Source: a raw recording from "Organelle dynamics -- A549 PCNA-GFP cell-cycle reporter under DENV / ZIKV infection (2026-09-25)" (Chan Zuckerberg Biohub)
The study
An imaging collection, not a single test. Live A549 human lung adenocarcinoma cells, endogenously tagged with PCNA-GFP and seeded at 70,000 per well, were left uninfected (well C2) or infected at MOI 5 with Dengue (C3) or Zika virus (C4), with 33 fields filmed per condition. The collection allows comparison of organelle and cell-cycle dynamics between conditions.

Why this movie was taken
It is one Zika field (well C4), not chosen for what it shows; it may be uneventful. Left: PCNA-GFP fluorescence (white), a reporter of S-phase DNA replication foci. Right: label-free phase of the same field, one plane. No channel reports which cells are infected. 91 frames, 30 min apart, from 3 to 48 h after infection; infection itself precedes the movie. 0.227 µm per pixel. Fluorescence is a projection that may not span the cells' full depth, reduced in size and shown at gamma 0.55 with fixed contrast; the brightest parts can saturate. Bleaching, drift and focus are uncorrected. Fields of one well can overlap, so they are not independent replicates.

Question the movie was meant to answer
How do the level and pattern of PCNA-GFP, and the shape, division and survival of the cells, change or stay the same over this period in the Zika-infected well?

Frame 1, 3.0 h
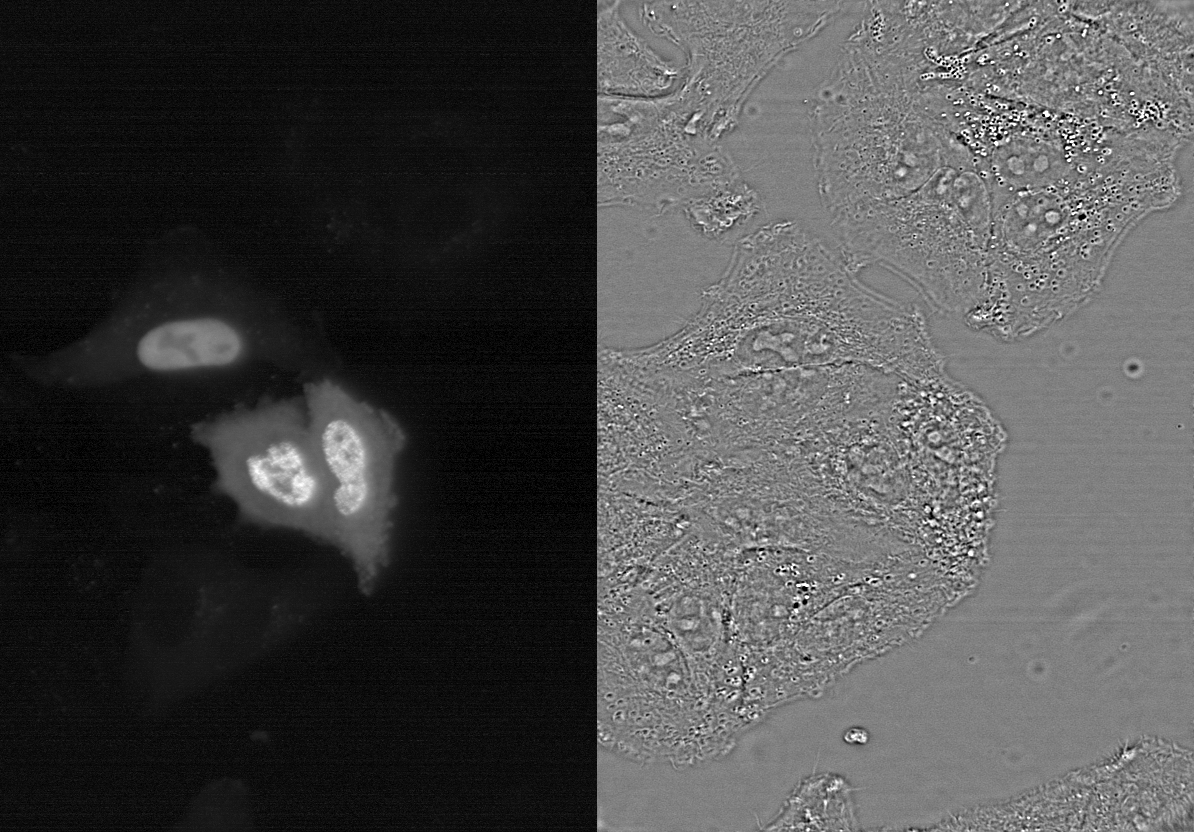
PCNA is the ring-shaped clamp that holds DNA polymerases on their template. It is spread through the nucleoplasm in G1 and G2 and gathers at replication sites in S phase, so the tagged protein lets us follow each cell's replication state. Zika, an RNA virus, replicates on remodelled ER membranes in the cytoplasm. Any effect on PCNA would therefore be indirect, through cell-cycle control, stress or death, and nothing here marks which cells are infected.

At 3 h the A549 cells form flat, spread islands with intact edges and visible nucleoli, and none is rounded for mitosis or clearly dying. Only three nuclei carry strong PCNA-GFP; most neighbours are nearly dark, probably because tagging or expression varies across the population, so replication can be read in only a few cells.

The upper bright nucleus holds PCNA evenly, excluded from its nucleoli, which fits G1 or G2. The two adjoining cells below show dense, granular PCNA, consistent with active S phase, plus substantial cytoplasmic signal. They match in level and pattern, so they may be sisters, but their nuclei are lobed or constricted, and abnormal chromatin could also contribute to the texture. Dark and bright granules crowd some cytoplasms, possibly lipid droplets or vesicles; this early, they cannot be attributed to virus.

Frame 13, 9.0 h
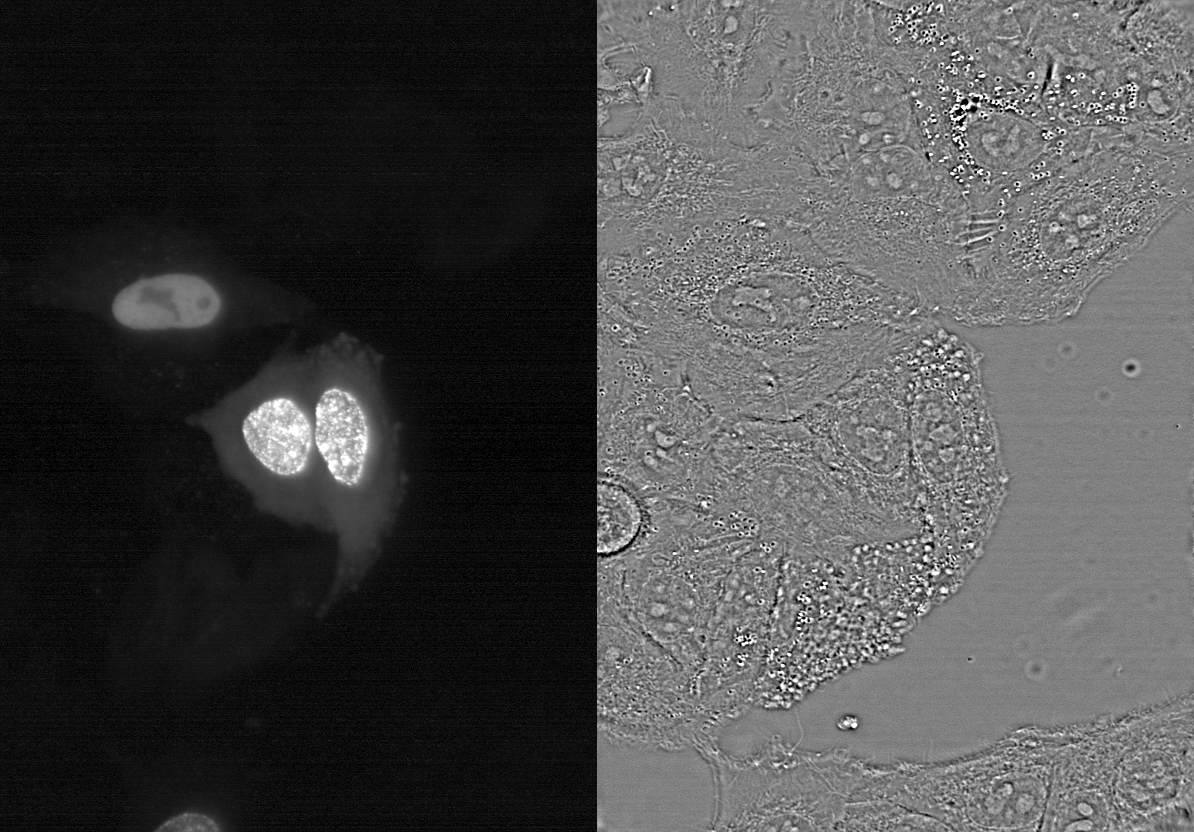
The paired PCNA-positive cells advance through S phase side by side, with the right one slightly ahead. Over six hours their lobed nuclei swell and smooth into ovals, and coarse PCNA patches become many sharp foci. By 9 h those of the right nucleus are more discrete and line its rim, as replication probably moves to later-firing chromatin. Nuclear signal rises while the cytoplasm dims slightly, consistent with import and loading of the clamp. Similar timing fits sisters but does not prove it, and the rounding-out suggests the earlier lobing was temporary, perhaps left from a recent division. The upper nucleus stays foci-free, so it has not visibly entered S phase.

The population is still cycling: cells round at 4, 4.5 and 7 h. The last two give way within half an hour to a coarse, beaded, blebbing cell surface that then spreads, as expected after mitosis, though daughters are not clearly resolved. Much of the dense granularity in the lower island is therefore the surface of a respreading cell, unlike the dark droplets persisting in the upper island. Another round cell now sits at the field edge. Neighbouring islands have spread and closed the gap between them, and a fourth PCNA-positive nucleus has entered. No cell is visibly lost, so there is no clear cytopathic effect.

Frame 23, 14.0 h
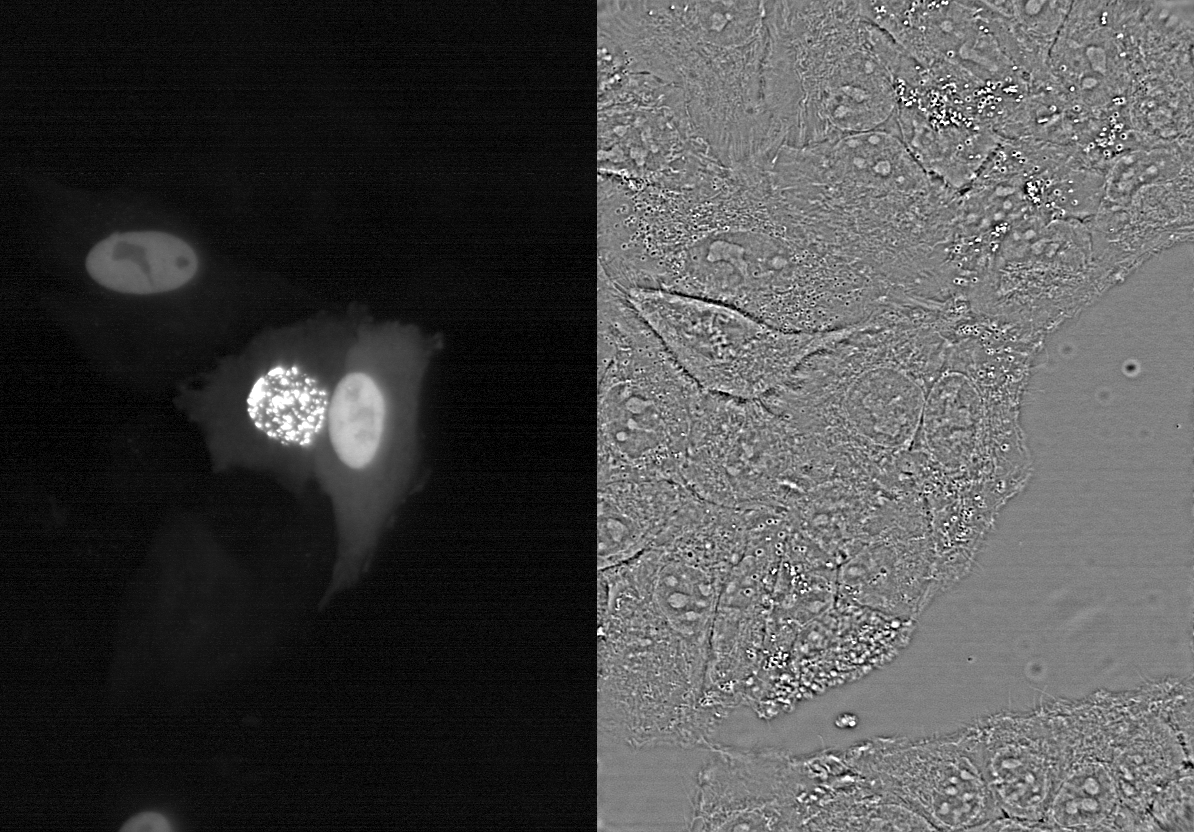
The right-hand PCNA-positive cell finishes S phase, and its neighbour follows more slowly. Its replication foci coarsen at 10–10.5 h, then by 11.5 h almost all are gone. PCNA is left even and excluded from nucleoli, as expected when the clamp unloads and the cell enters G2. The left cell reaches a similar pattern of few, large foci, typical of late-replicating heterochromatin, only at 14 h, so the pair are roughly 3–4 h apart, which sisters can be. Their cytoplasmic PCNA levels now differ across a clear boundary, with more in the right cell, so they are separate cells. The upper nucleus remains foci-free.

Division continues elsewhere: adjoining rounded, blebbing cells at 10 h and 12.5 h look like new daughters, and they respread quickly. The 12.5 h pair comes from a droplet-rich cell that rounded at 12 h, so granules probably do not block mitosis. Other cells round at 12.5, 13 and 14 h. The island fills its notch, with no clear death or cytopathic effect.

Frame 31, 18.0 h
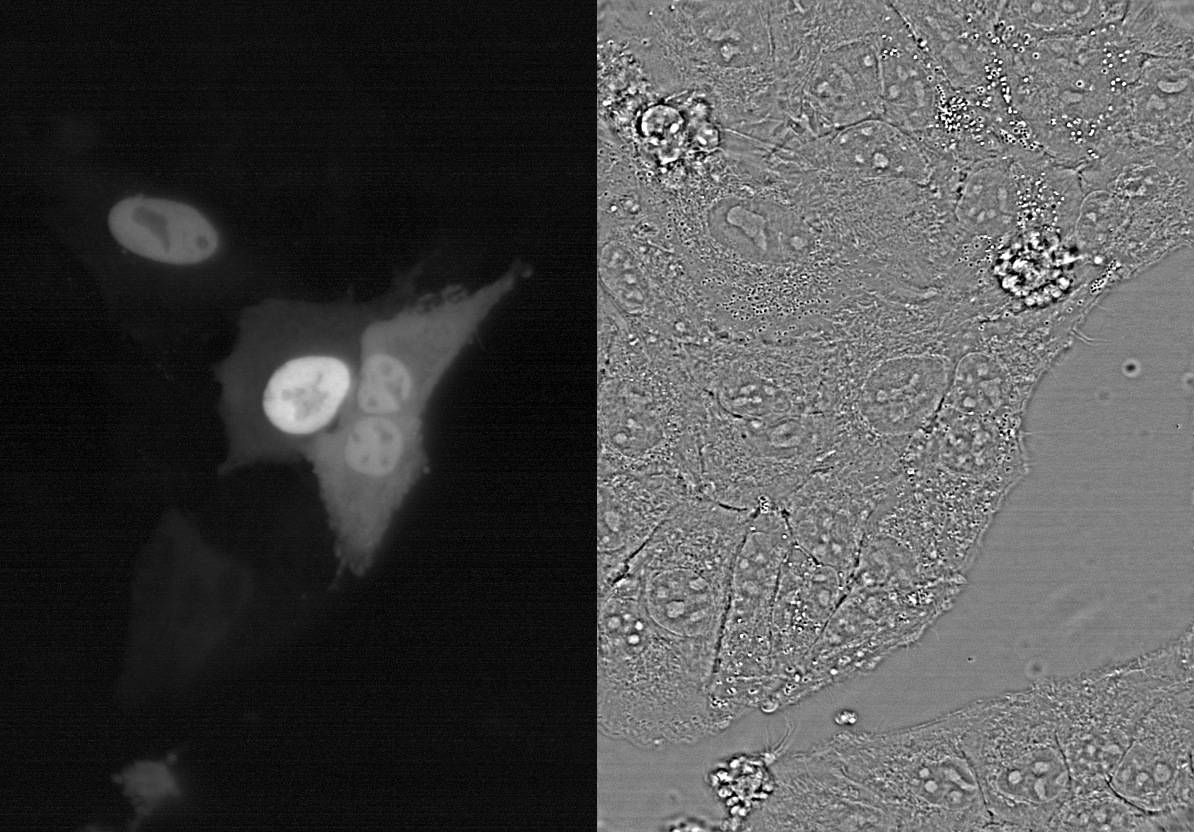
The right PCNA-positive cell divides about 3 h after its foci disappeared, supporting the G2 reading. At 14.5 h it is rounded on retraction fibres; PCNA has mixed through the cell, leaving two parallel dim bands where separating anaphase chromosomes exclude it. By 15 h two faint nuclei lie in respread, blebbing cytoplasm, divided by a notch and a thin straight seam, so cytokinesis is at least well advanced. Nuclear PCNA then slowly rises above the cytoplasm, consistent with import through rebuilt envelopes, and the seam becomes hard to see as the daughters flatten together.

The left cell loses its last foci between 14.5 and 15 h. PCNA remains even, outside nucleoli, fitting G2. The upper nucleus is still foci-free, so it is in long G1 or G2, or arrested.

Rough, blebbing cells now appear. One near the upper left forms at 17 h from a cell that contracted at 16.5 h, and stays rough at 18 h, an order that suggests death. Another appears near the upper right margin at 18 h. A PCNA-positive one at the lower edge follows a smooth round cell at 17–17.5 h, which fits mitotic exit; respreading or persistence will decide.

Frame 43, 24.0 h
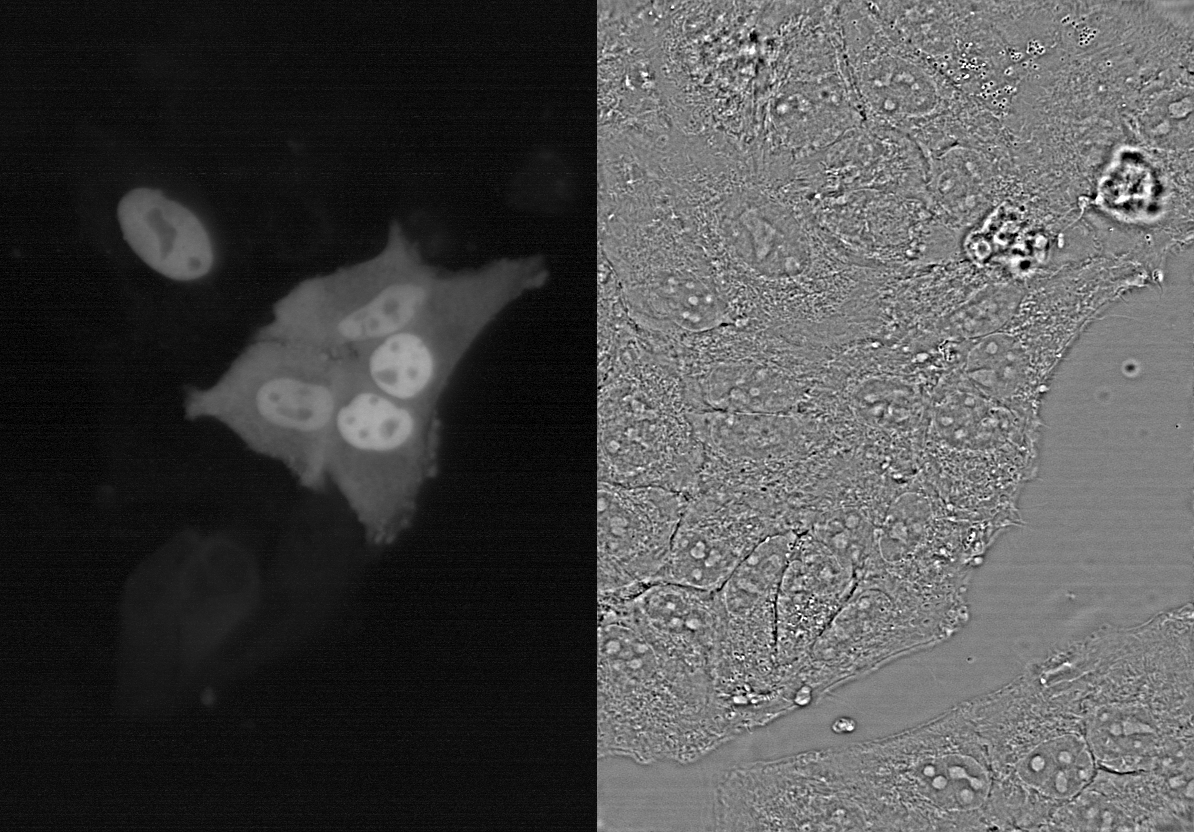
The left PCNA-positive cell divides at about 20.5 h, some 5.5 h after its last foci disappeared, so its G2 outlasted its neighbour's 3 h. Still flat at 20 h, it is pinched in two by a cleavage furrow at 20.5 h, with PCNA excluded from a chromosome bar in each half. At 21 h PCNA fills a blebbing, respreading cytoplasm around two faint nuclei, and by 24 h both nuclei have re-accumulated it across a thin dark seam between daughters. The right daughters brighten as import continues but stay foci-free, fitting G1; their nuclei lie pressed together and their boundary is no longer visible in PCNA. The upper nucleus, foci-free for 21 h, is increasingly consistent with arrest.

The lower blebbing cell respreads by 20 h, supporting mitotic exit. By contrast, the upper-left cell that roughened at 17 h remains a coarse mass lying over its neighbours seven hours later, a rough cell near the upper right margin shrinks and persists for 6 h, and another, first seen at 20 h, compacts beside it. These three are probably dying, though Zika cannot be assigned as the cause. Elsewhere a cell that rounds at 22 h is flat again by 23 h, probably another mitosis.

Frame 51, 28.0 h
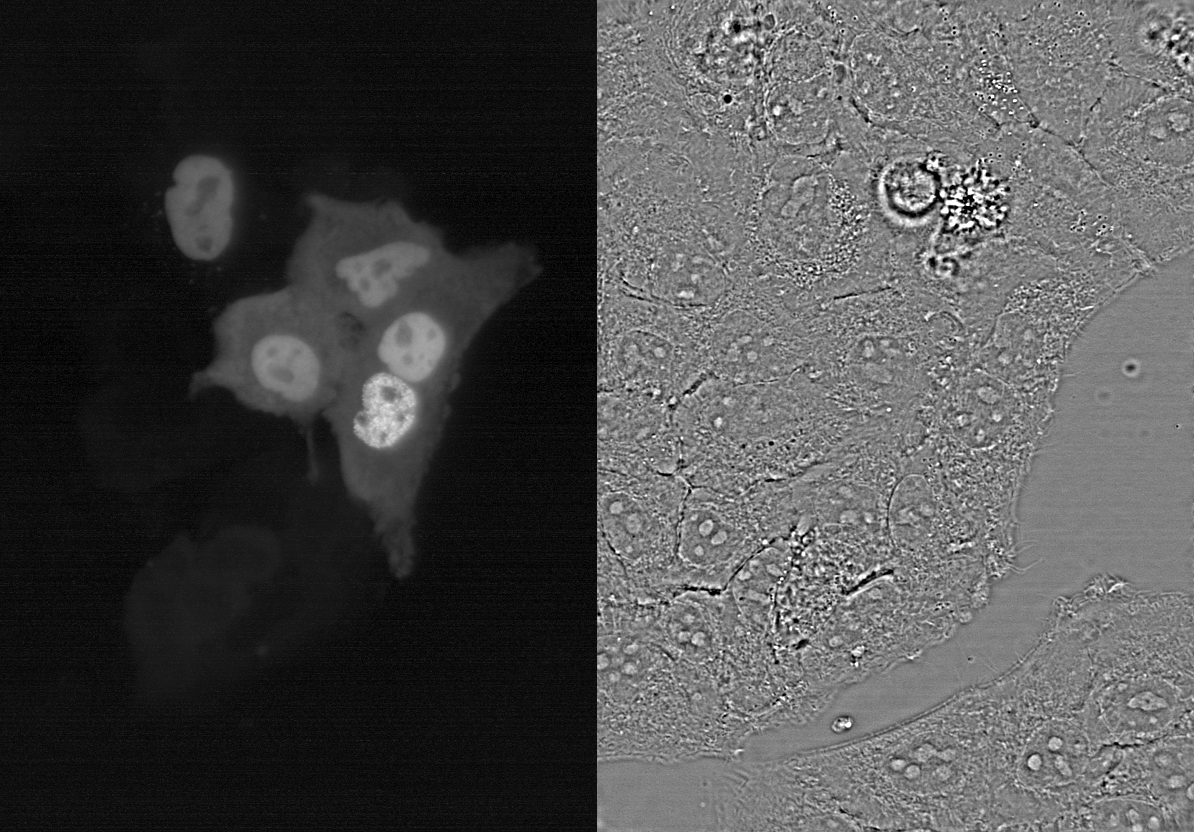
One right-hand daughter starts a new S phase between 25 and 25.5 h, about 10 h after division, as its even PCNA-GFP becomes dense, bright patches. These resolve into a finer granular pattern by 28 h, consistent with clamp loading at many early-firing origins. Its partner stays foci-free. Separate G1 lengths are possible because the two divided cytoplasms at 15 h, although no boundary shows in PCNA now. The replicating nucleus became lobed at 24.5 h, just before foci appeared, then partly rounded, so the lobing at 3 h need not have been left from division.

The left pair remains foci-free, as expected in G1, while a deepening cleft between their cytoplasms supports completed cytokinesis. The upper nucleus indents but still shows no replication.

Division continues: a cell rounded at the field edge at 25 h is pinched into two halves with bar-like chromatin at 25.5 h, and another rounds at 27.5 h and is rough by 28 h. Near the upper right, a rough cell persists beside one that roughened before rounding, which suggests death more than mitosis. The upper-left rough mass also persists.

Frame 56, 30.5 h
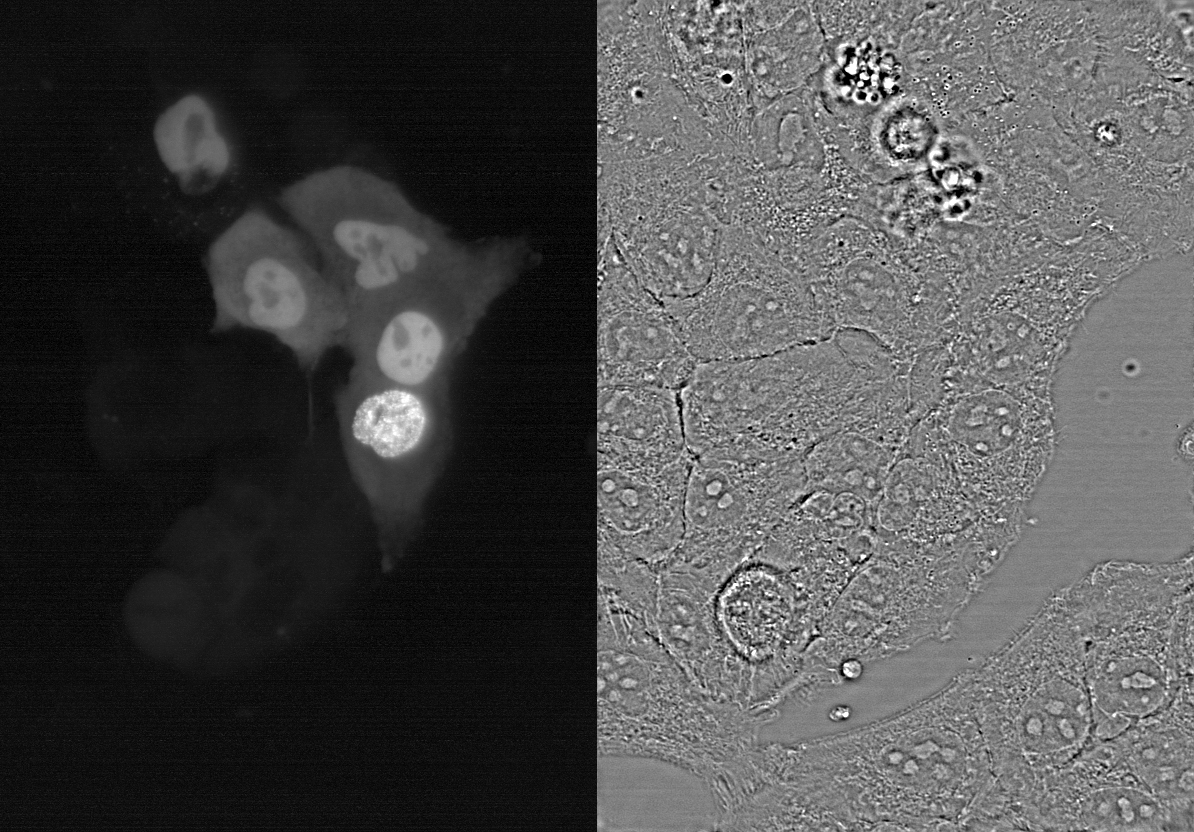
One daughter of the right pair remains in S phase about 5–6 h after its foci appeared. Its PCNA stays finely granular throughout the nucleus without late-type large foci, fitting early to mid S, while the nucleus rounds out. Its partner and both left daughters still lack foci. The left daughters' cytoplasms pull apart further, though contact remains at their base.

The upper, non-replicating nucleus changes: a PCNA-poor cavity expands at its lower pole from 28.5 h, with small PCNA-positive puncta outside. A perinuclear vacuole or organelle mass may be indenting it; Zika can remodel perinuclear membranes, but infection here is unproven.

The rough lower cell of 28 h flattens by about 29.5 h, supporting mitotic exit. Nearby, a faintly PCNA-positive cell rounds at 30.5 h, probably entering mitosis. Near the top, a newly blebbing cell appears at 28.5 h, then shrinks into coarse vesicles instead of respreading, while the older rough cell breaks down. Death, probably apoptotic, is therefore increasing locally alongside continued division.

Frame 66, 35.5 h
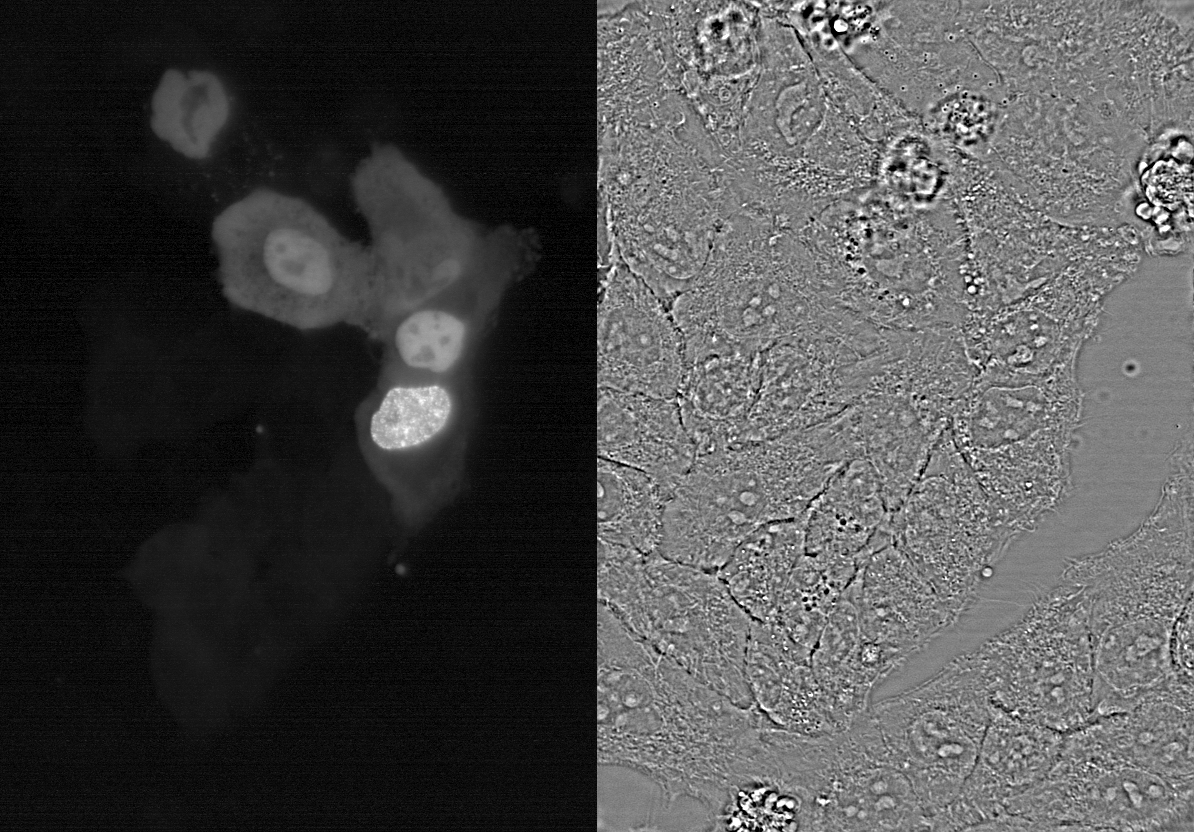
One left-pair daughter loses most of its nuclear PCNA while still spread. Its lobed nucleus stands well above the cytoplasm at 30.5 h, dims at 31 h, and after a second drop nearly matches the cytoplasm by 32.5 h. About three-quarters of the nuclear excess goes in two hours, while the cytoplasm measured beside it brightens only slightly. Mitotic envelope breakdown is unlikely without rounding. A leaky envelope or failing import could explain it, but the small cytoplasmic gain leaves PCNA degradation equally open. A small PCNA-positive patch from about 34 h may be residual or a partial recovery. Its sister retains nuclear PCNA, so the failure is cell-specific, and Zika's role is unproven.

The replicating nucleus now shows discrete foci and a PCNA-rich rim, fitting mid S phase about 10 h after onset; its partner remains foci-free. The upper nucleus's polar cavity closes by about 32 h, so it was transient, not a steadily growing vacuole.

The cell rounded at 30.5 h is already beaded and respreading at 31 h, supporting mitosis. A neighbour rounds at 31.5 h, blebs at 32 h and spreads in turn, and others round at 32.5 and 34.5 h, one of the latter leaving two adjacent flat nuclei by 35.5 h. Vesiculated cells persist near the top; new rough cells at the lower and right edges remain ambiguous.

